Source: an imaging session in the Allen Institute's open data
# Cells that answer after the picture has gone: an hour in the upper layers of mouse visual cortex

In this patch of primary visual cortex, about half of the neurons that clearly signalled a familiar picture did so after it had left the screen. These cells behaved quite differently from their neighbours that fired while the picture was on. The neighbours responded most when the picture had just changed. The late cells responded weakly to a change, built up with repetition, and grew stronger over half an hour.

The mouse supplied a second experiment of its own. It ran for 36 minutes and then sat almost still. Cells that had responded during the run, early or late, typically lost about half their response, and others became more active. In the still period the tissue rang at about 3 Hz after each flash. When the flashes finally ended, twenty previously quiet cells became intensely active for over a minute.

## The circuit and the experiment

Excitatory neurons in layer 2/3 of primary visual cortex combine input from layer 4 with local excitation, local inhibition and feedback. They send the result to higher visual areas. Here 420 of them were imaged in one field about 350 by 400 µm, 175 µm deep, in a five-month-old male mouse of the Allen Institute's Visual Behavior project.

The cells carried GCaMP6s, a slow calcium indicator. Activity is given as percentage change in fluorescence (ΔF/F), after removing the glow of the surrounding axons and dendrites, called the neuropil. A cell's "response" to a flash means the new activity it added, beyond what lingered from the flash before.

One of eight natural pictures was flashed for 0.25 s, followed by 0.5 s of grey, over and over. The mouse earned water by licking when the picture changed. It had seen these pictures in 20 earlier sessions. The hour held 227 changes and 146 omitted flashes. Five minutes of grey came before and after, and a 30 s film shown ten times closed the session.

While running, at an average of 30 cm/s, the mouse caught 84% of changes. Once it sat, its pupil was 16% narrower and it caught 29%. It licked on 3 of 33 sham changes, though it often licked too early. All measurements below come from this one session. Other work and guesses are marked as such.

## Few cells respond strongly, but the rest are not blind

Only 57 cells (14%) were clearly driven, meaning that some picture reliably held them at least 5% ΔF/F above their level for a typical picture. No cell passed when picture labels were shifted in time. Of the 57, 51 answered just one picture, and each picture recruited between 5 and 15 cells. The median effect was 10% and the largest 140%. Eight cells supplied half of the summed signal.

The count depends on the bar: 150 cells passed at 2%, and 28 at 10%. The 363 cells left out still identified the picture on 88% of flashes during the running period, against a chance level of 12.5%. The neuropil around them did about as well, however, so that weak signal need not be their own.

The film reliably drove 180 cells (43%) by more than 5%, on the easier test of a peak at any moment. It recruited 40% of the picture-driven cells and 43% of the others. Silence during the task therefore said little about whether a cell could respond. The likely cause is narrow tuning, since a moving film offers far more features than eight still pictures. Familiarity may add to it: in this task, familiar pictures are known to evoke sparser responses than new ones (Garrett and colleagues, eLife, 2020).

## Onset cells and gap cells treat repetition in opposite ways

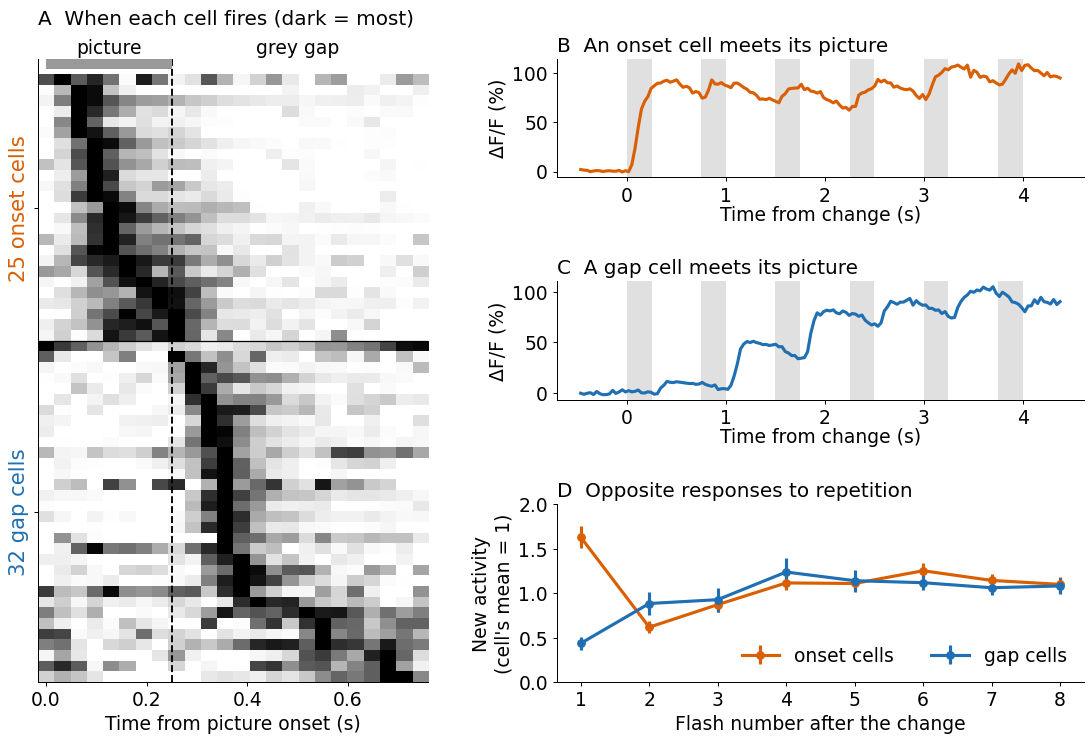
*A: timing of each driven cell for its preferred picture. B, C: two strong examples, averaged over changes in the running period; grey bars are flashes. D: group means with standard errors; after a rewarded change, the mouse stopped to drink during flashes two and three.*

The driven cells fell into two groups by timing. Twenty-five "onset cells" did most of their firing during the picture, peaking a median of 0.13 s after it appeared. Thirty-two "gap cells" fired mainly in the grey interval. Their median peak came at 0.36 s, about a tenth of a second after the picture vanished, and a few peaked much later. That is much the same delay as the onset cells show, so most were probably giving offset responses: the return to grey is itself a visual event.

The groups were intermingled, had similar median responses, and each covered all eight pictures. Gap cells were thus reporting which picture had just gone. The very strongest cells were mostly onset cells, leaving gap cells about a third of the summed signal. When a flash was omitted, both groups gave only a few per cent of their usual response.

Timing predicted how a cell adapted, with a rank correlation of 0.77 between later firing and greater build-up. Nearly all onset cells responded less to the second flash of their picture than to the first, typically a third as much in the running period. Much of that dip coincided with the mouse stopping to drink, and the responses partly recovered afterwards. On changes that the sitting mouse ignored, the second response was about 70% of the first. At matched running speed, the first flash evoked roughly 1.4 times as much as later ones, so the preference for change was modest. After one omitted flash the next response was 1.7 times the usual size, probably through recovery from adaptation.

Gap cells did the reverse. In 28 of 32, the first flash evoked less than the third to eighth, with a median ratio of 0.31. They reached full strength by about the fourth flash. An omission did not boost them.

Licking, or the braking that goes with it, probably explains part of the weak start. Repeated flashes that drew a mistaken lick drove gap cells only about half as strongly as usual, but still about twice as strongly as rewarded changes did. A weaker build-up remained on changes that the sitting mouse ignored. There the first response was 0.55 of the next three and, less reliably, about two thirds of flashes three to eight. Nor is it only calcium piling up: 23 of 32 cells gave larger responses to later flashes even when they began from rest.

The two groups therefore carry different news. Onset cells alone identified the picture about equally well on first and later flashes (78% and 80%). Gap cells improved from 40% to 61%.

Other work has found roughly equal numbers of depressing and sensitizing cells in this layer during prolonged gratings. It linked depression to parvalbumin interneurons and sensitization to somatostatin interneurons (Heintz and colleagues, Nature Communications, 2022). This session ties the direction of adaptation to the moment at which a cell fires. One guess is that each flash both drives onset cells and inhibits gap cells, and that the rebound from this inhibition grows with repetition. Another is that repeated flashes build a negative afterimage in the retina, which gap cells see against the grey. The recording cannot separate these.

## Over half an hour, strength shifts while preference holds

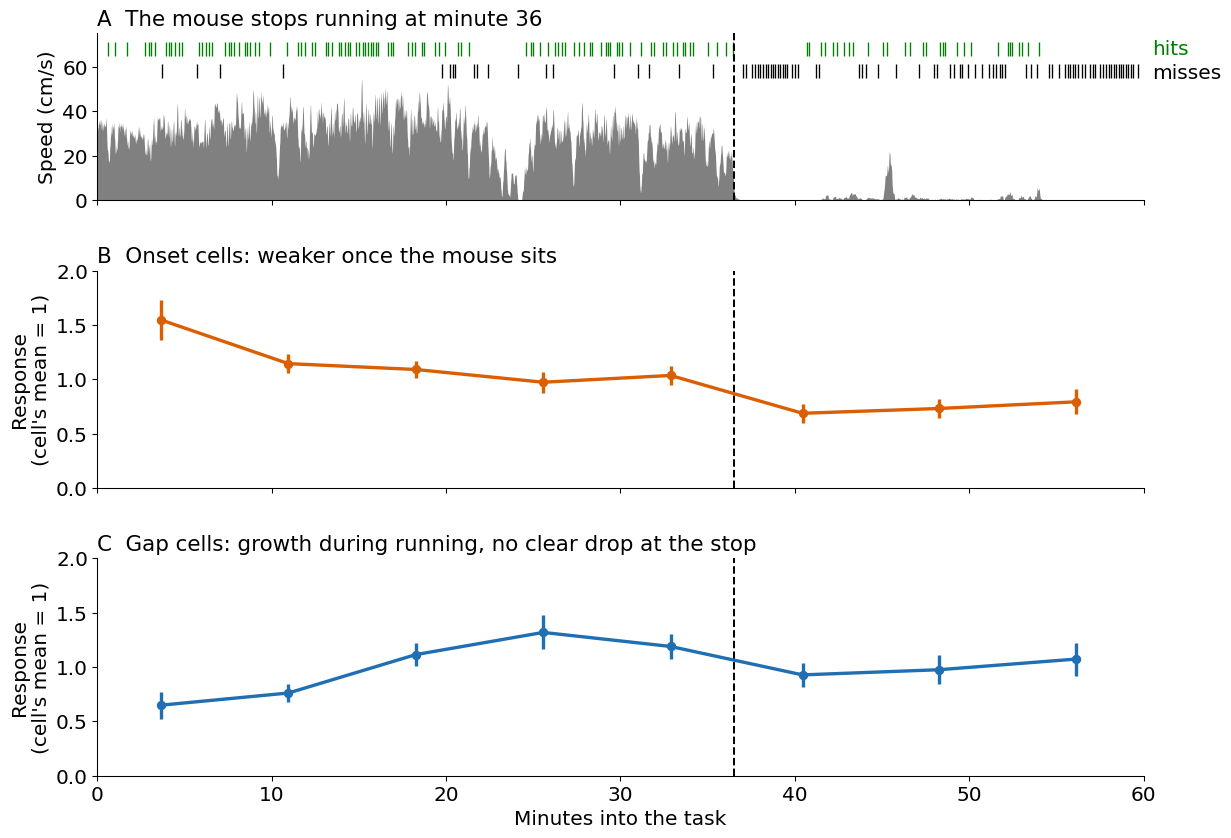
*Running and performance (A), and the two groups' responses to repeats of their preferred pictures (B, C; means with standard errors). At the stop, the mean in C combines cells that fell with cells that rose.*

Gap cells also built up on a scale of minutes. Between the first and last 12 minutes of the running period, counting only flashes seen at a run, 25 of 32 strengthened. The median gain was 1.7-fold. Several showed an individually significant rise, and none a significant fall.

Onset cells were mixed. Some faded steeply, pulling the group mean down, but others grew and the median cell barely changed. The faders included the strongest cell in the field, which fell to 29% of its early response. That one loss offset the gains elsewhere, so the total over all 57 cells changed by only 4%. Without that cell, the summed onset response was steady and the total rose by about a quarter.

Gaze drifted and the pupil widened over this period, but the gap cells' gain survived matching for gaze (1.5-fold) or pupil size (1.9-fold). A drifting focus is also an unlikely cause of it. Resting brightness, relative to the surrounding neuropil, was steady to within about 4% in most cells, and changes in brightness did not predict which ones grew. The field did slide about 30 µm sideways over the hour, and the strongest cell dimmed as it faded, so drift may have affected single cells.

Preferences were steadier than strengths. Between the running and sitting periods, 24 of 25 onset cells and 24 of 32 gap cells kept the same best picture. That is 48 of 57, compared with 54 of 57 between interleaved sets of trials. Membership was looser. Of 63 cells that passed the 5% bar in the running period alone, 36 passed it again while the mouse sat, joined by 15 others.

A plausible reading is that stable connections fix what each cell prefers, while slow changes in inhibition or neuromodulation set how strongly it fires. Because the pictures were already so familiar, the shift may recur every day. One session cannot tell.

## Sitting changes which cells respond but leaves the picture readable

Across the 12 minutes on either side of the stop, 21 of 25 onset cells weakened, to a median of 55% of their earlier response. Elapsed time is not the whole cause, since 23 of 25 also weakened during brief halts within the running period.

Gap cells as a group fell to a median of 80%, which was not a reliable drop, but that figure hides an exchange. Gap cells identified earlier in the run lost half their response at the stop, just as onset cells did. Those identified late in the sitting period had held steady or grown. The latest-firing gap cells lost the most. Brief halts, most of them with licking, also roughly halved the typical gap cell's response.

Meanwhile the undriven majority became busier, going from 0.33 to 0.51 calcium transients per cell per minute. Brief earlier halts did not have this effect, so it seems to need a lasting change of state. Mean activity over all cells stayed near 0.9% ΔF/F. Activity had moved from a few selective cells to many others.

Little information was lost. The whole population identified the picture on 97% of held-out flashes in the running period and 92% in the sitting period. In two stretches the mouse ignored all 47 changes, yet the cells identified the new picture from its first flash in 94% of them. These misses probably reflect lost motivation or a failure further along the pathway. Visual cortex was not wholly unrelated to the outcome, though. While the sitting mouse worked on and off, onset cells responded about 1.6 times as strongly on hits as on misses, a difference that arousal or movement could produce.

Running is well known to raise visual gain in this layer, with disinhibition and neuromodulation among the proposed causes. Here that gain acted on most onset cells and on many gap cells. Running, arousal, gaze and thirst changed together, so their shares cannot be assigned.

## The resting cortex rings after each flash

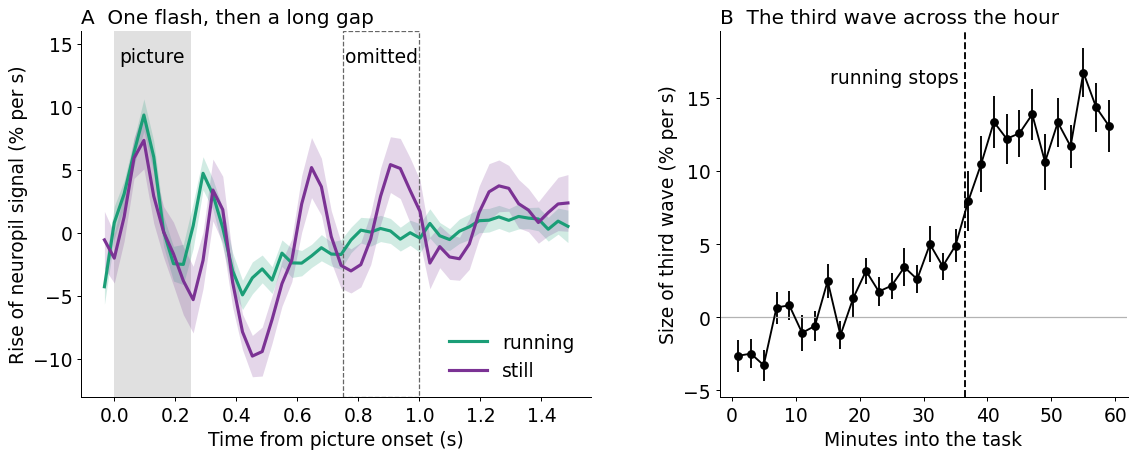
*A: rate of rise of the neuropil signal after a flash that was followed by an omission (64 running and 49 still cases). B: the third wave, measured from the trough before it, in two-minute steps.*

The neuropil pools the activity of many axons and dendrites. In the running mouse it rose twice per flash, at 0.10 s and at about 0.3 s, following the picture's arrival and departure as the two cell groups did. In the still mouse a deep trough followed, and then a third wave at 0.65 s, when nothing was happening on the screen. This wave appeared for all eight pictures. Its size averaged 13% per second in the sitting period, against 1% per second during running.

Omissions let the sequence run on. A fourth wave came at 0.90 s and a faint fifth near 1.26 s, giving a rhythm of about 3 Hz. The fourth falls almost where the response to the missing picture would have been, and could be taken for a prediction. Its place in a roughly regular series favours a simple echo, without ruling prediction out.

Stillness favoured the ringing: even brief halts in the running period brought a third wave of about 9% per second. Yet it was not a direct readout of speed or pupil size. In the sitting mouse it was about as large with a wide pupil as with a narrow one, and it persisted during the few late bouts of running. It had also been creeping upward for half an hour before the stop, and then more than doubled within minutes. Brain movement showed no matching rhythm.

Visually evoked oscillations of 3 to 5 Hz are known in mouse visual cortex (Einstein and colleagues, Journal of Neuroscience, 2017). Familiar stimuli promote oscillations near 5 Hz (Gao and colleagues, Journal of Neuroscience, 2021). The ringing here is probably related, and may arise from cycles of inhibition and rebound in cortex and thalamus. Its slow growth hints that the circuit was drifting towards rest well before the animal sat down.

## Twenty cells wake when the flashes end

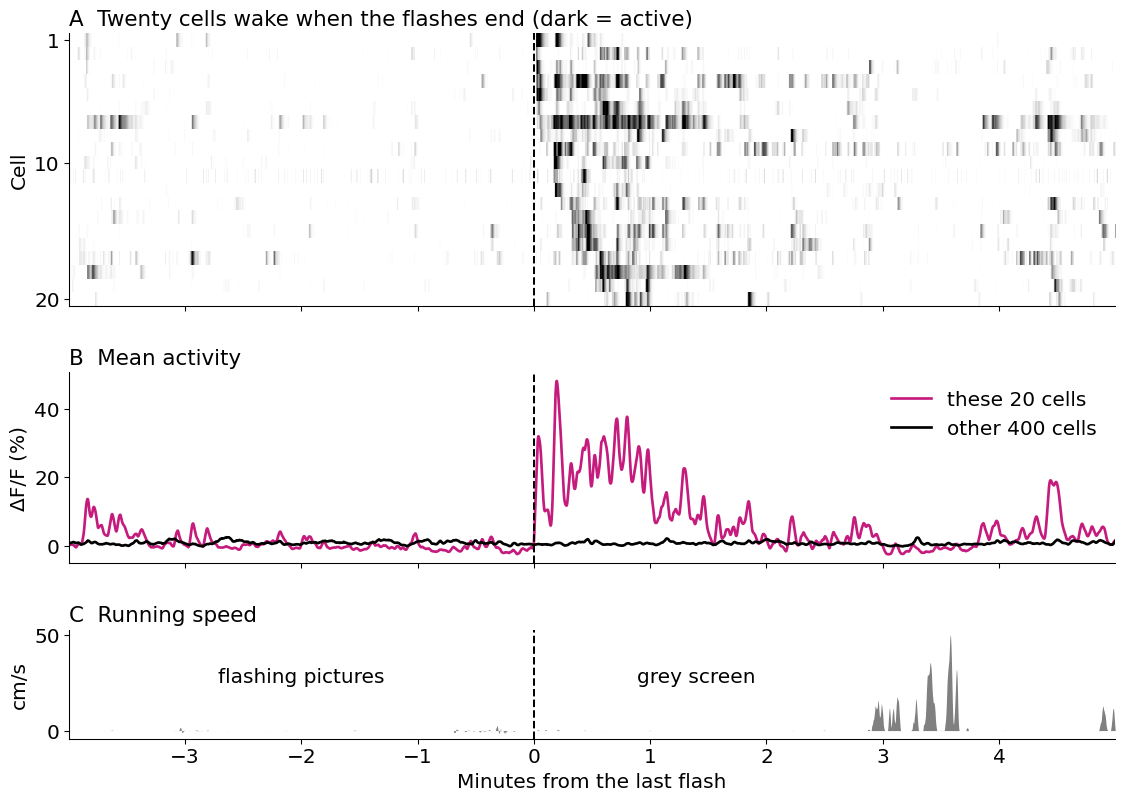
*Cells chosen for their high activity in the first minute of grey. Each row in A is scaled to its own peak.*

Suppression was hard to see during the task, because most cells were already nearly silent. About twenty cells dimmed by more than 2% for a particular picture in a way the neuropil could not explain, fewer than half of them by more than 3%. About a dozen cells rose during omissions, very few by more than 5%.

The end of the task had a much larger effect. In the first minute of grey, 20 cells (5%) exceeded 5% ΔF/F and were more active than in any minute of the preceding hour. A typical task minute held one such record-setting cell, and the most exceptional held 15. The twenty went from 0.9 to 10.6 transients per minute, and their mean level rose from 1% to 24%. The other 400 cells did not increase. The group was scattered across the field, and only one member was picture-driven.

Eight of the cells fired within three seconds, and the others joined over the following minute. The surge faded within about two minutes. Apart from a few licks in the first seconds, the mouse sat still throughout it. Its mean pupil size was unchanged, and the neuropil brightened by only 2%. Running later quietened the group. When the mouse settled again, about four minutes after the last flash, they fired at three times their rate in the late task, although that period played no part in choosing them. They had been almost silent during the opening grey screen, when the mouse was running.

These may be cells that fire in quiet rest and are held down by both flashing pictures and running. Their overshoot would then be a rebound from an hour of suppression. Two observations argue for caution. The first burst began about 0.8 s after the last picture vanished, yet ordinary omissions left a longer gap and evoked almost nothing in these cells. Some unlogged event at the end of the task may therefore have triggered it. The end of the film also produced no reliable second surge, although the pupil was wide by then. The surge is large and clear, but it happened once, and its cause is a guess.

## What the session suggests

In this field, a familiar picture was represented twice in each cycle, by largely separate cells. One set marked its arrival and modestly favoured change. The other marked its departure and gained strength with repetition, over seconds and over tens of minutes. Most of the first set and many of the second were stronger while the mouse ran. Beneath a nearly constant mean level of activity, the circuit kept changing which cells were active and when, while the identity of the picture stayed readable throughout. Whether the same division holds in other mice, or for unfamiliar pictures, remains to be tested.

